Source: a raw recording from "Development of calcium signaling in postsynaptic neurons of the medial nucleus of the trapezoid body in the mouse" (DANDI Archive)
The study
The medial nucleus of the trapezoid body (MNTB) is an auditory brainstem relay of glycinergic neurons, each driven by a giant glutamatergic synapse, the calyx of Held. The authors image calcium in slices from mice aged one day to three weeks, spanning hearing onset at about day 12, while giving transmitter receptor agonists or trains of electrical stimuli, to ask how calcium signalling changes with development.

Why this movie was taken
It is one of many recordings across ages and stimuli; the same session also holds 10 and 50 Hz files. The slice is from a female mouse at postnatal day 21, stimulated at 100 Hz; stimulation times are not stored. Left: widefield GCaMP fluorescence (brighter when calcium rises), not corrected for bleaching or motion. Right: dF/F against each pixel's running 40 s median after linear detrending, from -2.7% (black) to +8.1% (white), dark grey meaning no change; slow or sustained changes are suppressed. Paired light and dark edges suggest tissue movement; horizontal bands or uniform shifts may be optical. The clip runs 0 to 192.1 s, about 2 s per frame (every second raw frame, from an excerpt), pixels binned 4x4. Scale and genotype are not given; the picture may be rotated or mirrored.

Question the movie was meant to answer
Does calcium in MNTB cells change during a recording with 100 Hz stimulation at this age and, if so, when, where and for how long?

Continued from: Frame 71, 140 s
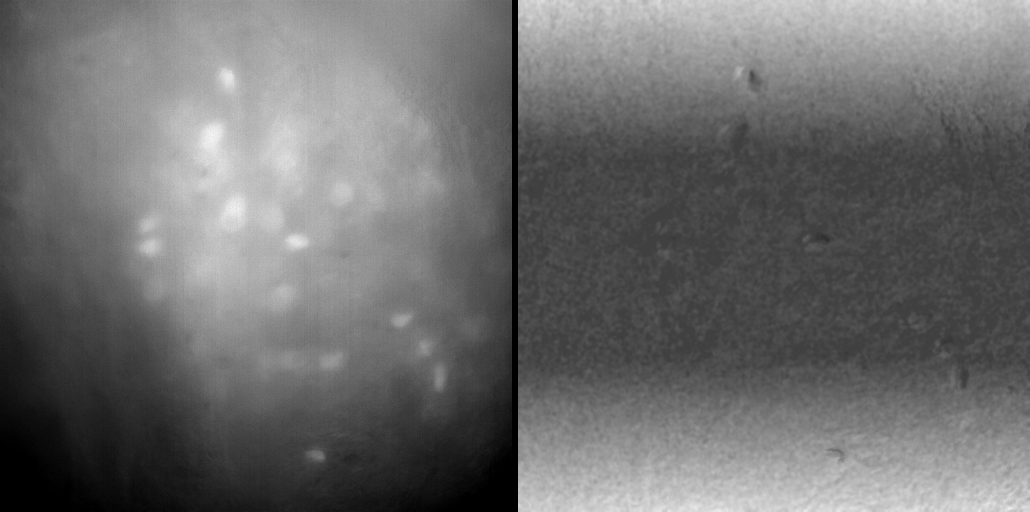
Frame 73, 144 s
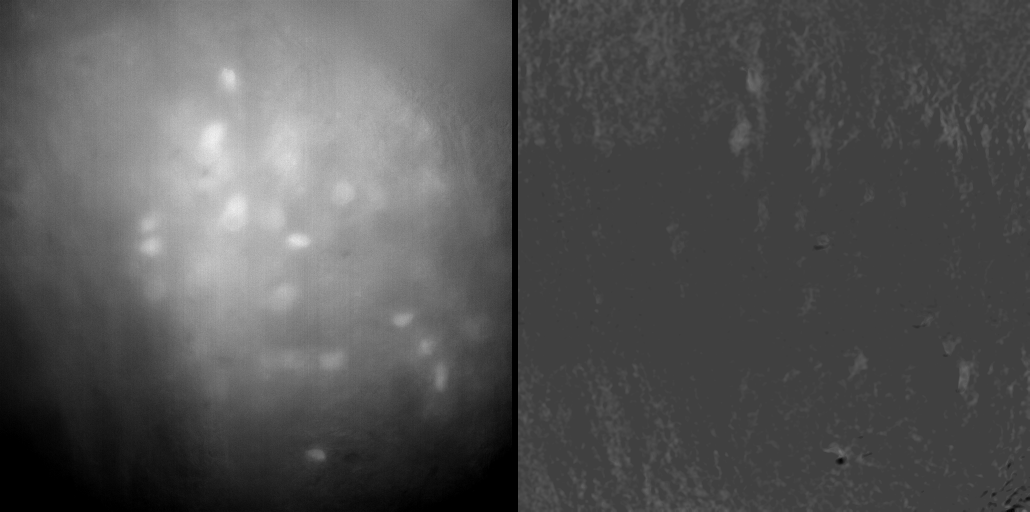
The MNTB neurons again show no calcium rise that can be tied to a train. The lowest lateral cell, dark-flanked at 140 s, is now faintly light, as are the cell at the far end of the group and its neighbour. In each, the light patch sits off-centre toward the same side, the side that was dark at 140 s, and the somata have shifted slightly that way. Allowing for the shift, the lowest lateral cell does not rise above its surroundings, so slice movement explains it better than calcium entry.

Both margins fell most of the way to baseline by 142 s and the rest by 144 s, with no cellular signal left behind, supporting an illumination change over neuropil calcium. The flatness of this frame is not evidence of steady calcium: the fluorescence itself is sliding down, about 3% since 128 s, and a steady slide is exactly what a running median hides. Cells and the tissue between them dim together, so waning light, bleaching or defocus is likelier than calcium leaving every compartment, and a small slow response could be concealed.

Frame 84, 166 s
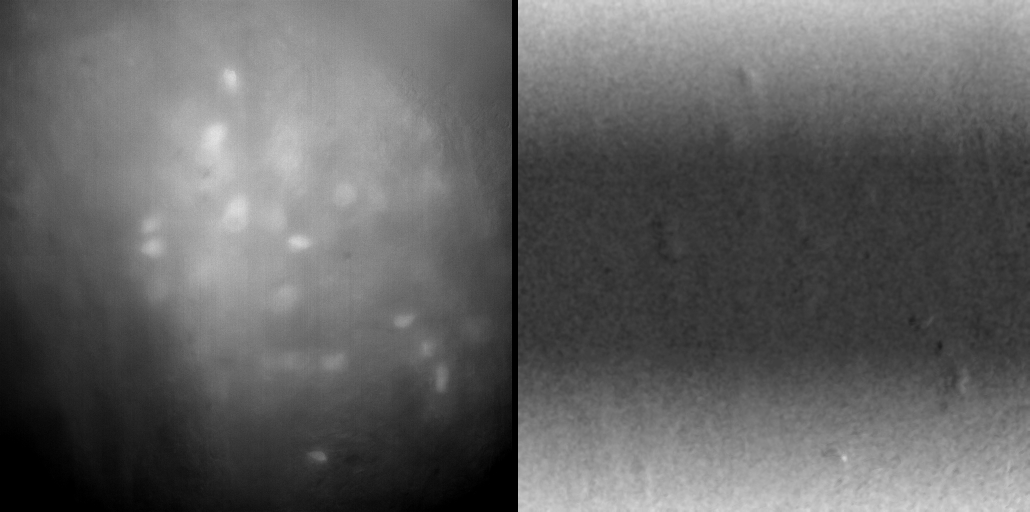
The MNTB neurons still show no calcium rise that can be tied to a train, while the whole field dims. Fluorescence fell through about 154 s and then levelled off, some 6 to 7% below its value before the slide began. Somata, neuropil and cell-poor tissue all lost nearly the same proportion of their signal, so a drop in light, with some bleaching, is likelier than calcium clearance. Slice displacement put light and dark flanks on the elongated cell, the uppermost lateral cell and the isolated marginal cell at 148 s. By 152 s dark patches dominated in several somata, probably from displacement or defocus, since no rise came before that calcium clearance could follow. These patches faded by 158 s and nearly vanished at 162 s, one of the clearest views so far, when no soma stood out. The lowest lateral cell's lightness at 144 s had become a dark spot by 148 s.

By 166 s both tissue margins are far above baseline in straight, graded bands, while the soma-rich middle sits slightly below it. Calyx-driven activity should favour those somata, so an illumination change is likelier. Small marginal responses could be masked, and brief ones missed between frames.

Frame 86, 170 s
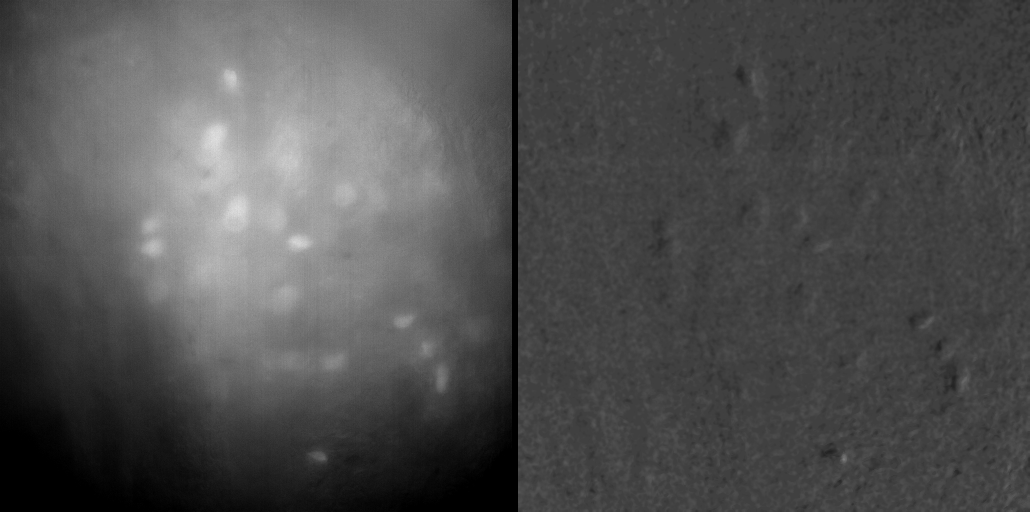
The MNTB neurons still show no calcium rise that can be tied to a train, and the slice appears to be sliding further in one direction. Faint flanks at 166 s strengthened through 168 s. By 170 s the elongated cell, the lateral group, several central somata and the cell at the far end of the group all carry a dark flank with a light one on the same opposite side. The paired neurons are mostly dark, with little light partner, which fits the same shift and perhaps slight defocus. Firing driven by separate calyces would brighten whole somata rather than give them a common polarity.

Both margins stayed far above baseline at 168 s, then fell to it together by 170 s without leaving a signal in any cell. Neuropil calcium would not be expected to clear so uniformly, so this strengthens the case for changing illumination. With the margins flat, the isolated cell's light spot remains beside a clearer dark patch, favouring displacement over the small calcium rise that the bands could have masked.

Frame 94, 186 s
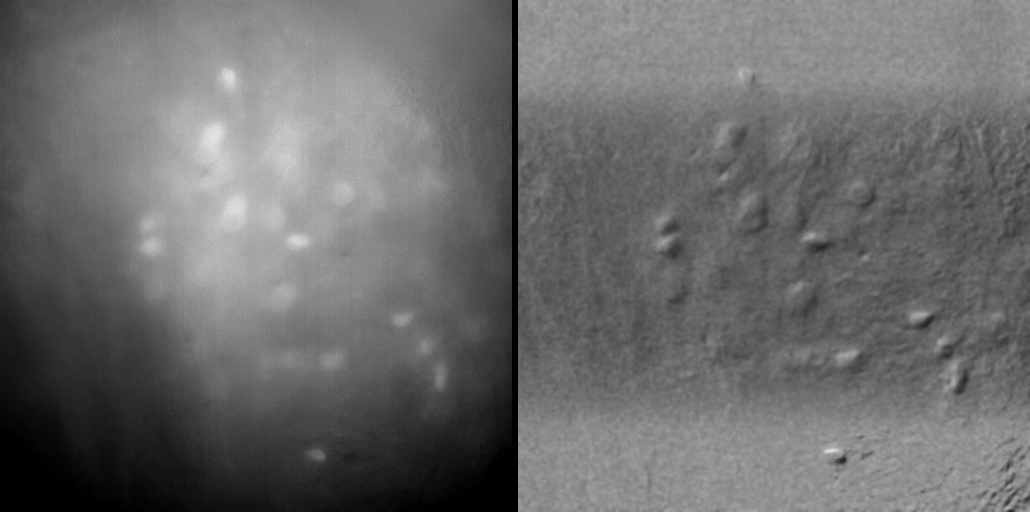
The MNTB neurons still show no calcium rise that can be tied to a train; a steady slide of the whole slice now dominates. Their edges faded until 178 s, when no soma stood out, giving another nearly still view of quiet cells. Faint dark patches returned at 180 s, and by 184 s almost every soma had gained a light flank facing the far end of the group and a dark one opposite. The somata moved that way step by step from 180 to 186 s, while fibrous tissue between them took on the same relief. A synchronous train could recruit many cells at once, but calcium entry would not give somata and fibres a common polarity.

The soma-rich middle also brightens gradually from 180 s, reaching nearly 2% above its 178 s level by 186 s. This is where calyx-driven activity belongs, but the tissue between cells brightens in the same proportion, so recovering light is likelier, and a diffuse neuropil response is not excluded. The lowest central soma is mostly light at 184 and 186 s and gains about half a percent on its surroundings, so a small rise there remains possible. The margins brightened strongly in straight bands by 186 s, probably optically, hiding responses there.

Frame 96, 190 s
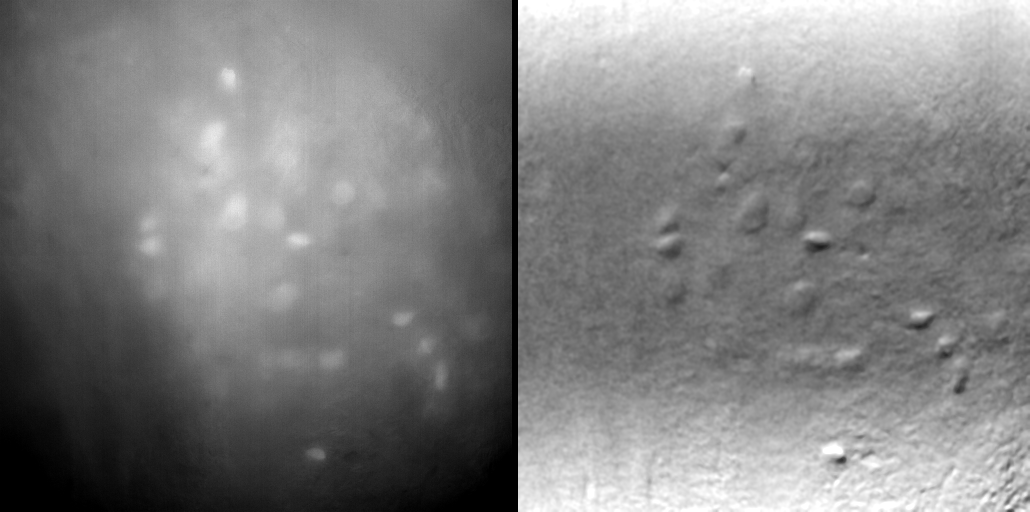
The tissue around the MNTB neurons keeps brightening, and the soma-rich middle is now about 2% above its running baseline. A train recruiting many calyces could raise neuropil calcium there, but the rise has built up over some 10 s, and somata, neuropil and cell-poor tissue share it in nearly equal proportion, so recovering illumination is likelier. Individual somata disagree: the lowest central soma and the uppermost lateral cell gain half a percent or so on their surroundings, while the upper bright soma and the blurred profile near the pair lose some. Mixed signs fit a change of focus better than shared synaptic drive, though small rises are not excluded.

The displacement that began by 184 s persists and grows: the paired neurons, the elongated cell and the lateral group keep light flanks opposite dark ones. Both margins brighten still more by 190 s in straight bands, probably optically, which could hide marginal responses.

Across the views so far, no soma gave a clear rise and decay beyond about 1%. That does not show that calcium is unresponsive at this age, because train delivery, axon recruitment and small or brief signals remain unresolved.

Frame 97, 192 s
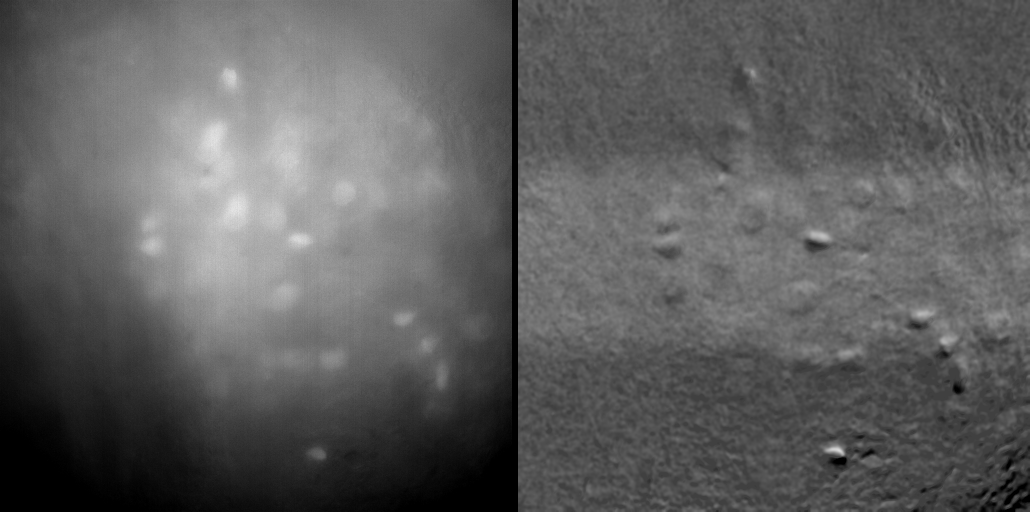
The MNTB neurons finish the recording without a calcium rise that can be tied to a train. The soma-rich middle stays about 2% above its running baseline, hardly changed since 190 s, so it has neither peaked sharply nor decayed as a GCaMP transient should. The lightening spans tissue between cells and stops at straight boundaries. With both margins falling in the same 2 s from far above baseline to just above it, changing illumination is likelier, although the clip ends before any decay could be judged.

The slice moves sideways again: the elongated cell and lateral group keep light flanks opposite dark ones, though several central somata lose theirs. The isolated marginal cell shrinks to a light crescent beside a strong dark one, so the band probably inflated its brightness at 190 s. The lowest central soma is still light, but dark patches now lie along its opposite side, weakening the case for calcium there.

For the movie's question, no timed, cell-wide response can be identified. Whether the train reached these cells is unknown, and small, brief or sustained signals could have been missed.

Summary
MNTB principal neurons are glycinergic cells, each normally driven by one calyx of Held. Glutamate from the calyx fires the cell, and calcium then enters through voltage-gated channels and any calcium-permeable glutamate receptors. GCaMP brightens if that entry outpaces buffering and extrusion. In other work, brief spikes and reduced NMDA receptor input limit calcium entry per spike near this age.

Here, about fifteen GCaMP-bright profiles, probably somata, stayed visible for 192 s. In the stillest views, at 40, 44, 60, 162 and 178 s, no soma stood out. At other times, notably 28–30, 64–70, 84–96, 136–138, 170 and 182–192 s, somata carried light and dark flanks as the slice moved by up to a few pixels. Once that movement is allowed for, no soma rose and decayed by more than about 1% against its surroundings. The largest candidates were a blurred profile near the paired cells (74–78 and 96–104 s) and the lowest lateral cell (98–102 s), each as focus also changed. The whole field brightened by about 2% at 68–70 and 94–98 s, dimmed by about 6% from 134 to 154 s, and brightened by about 3% from 180 s to the end. Margins brightened or darkened in straight bands, probably optically. A ring at the dim margin from 98 s matched no cell.

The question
The movie answers only partly. It shows no calcium change that can be assigned to a 100 Hz train, so no onset, location or duration can be given. The best evidence is that somata held steady against their surroundings, both in the stillest frames and with movement allowed for; a whole-soma rise of 2% lasting several seconds should have been seen. In a seven-day-old slice from the same study, some somata rose by up to about 5% and decayed over about 10 s. The late brightening of the soma-rich middle is the most tempting field-wide event, but tissue between cells shared it in proportion, so changing light is likelier than calcium. A diffuse neuropil signal is not excluded. Stimulus times are unknown, and brief, small or sustained signals could be missed. The movie therefore cannot separate unresponsive calcium from an undelivered train or unrecruited axons.

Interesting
1. No bright soma showed a clear spontaneous transient in 192 s. With cochlear drive removed, these neurons may be silent, or their spikes may admit too little calcium to detect. Confidence is moderate to high for absent large, lasting events and low for silence. Cell-attached recording during faster, motion-corrected imaging would test this, with potassium or glutamate as a positive control.

2. The blurred profile near the pair lightened twice, by about 1%, fading over several seconds each time. This could be a weakly responding or out-of-focus neuron, but both events coincided with slice movement and with other cells sharpening or blurring, so focus is likelier. A calcium-insensitive fluorophore imaged alongside, or a z-stack at each time point, would decide.

3. The brightening at 94 s grew from the dim margin across the field and was mostly gone by 100 s, while a ring appeared at 98 s, slid away by about 116 s and left a halo until about 130 s. A glial or neuropil wave is conceivable, but stray light around a bubble or debris is much likelier. Simultaneous transmitted-light imaging and a calcium-insensitive channel would distinguish them; if it recurs in tissue, glia-targeted GCaMP could follow.

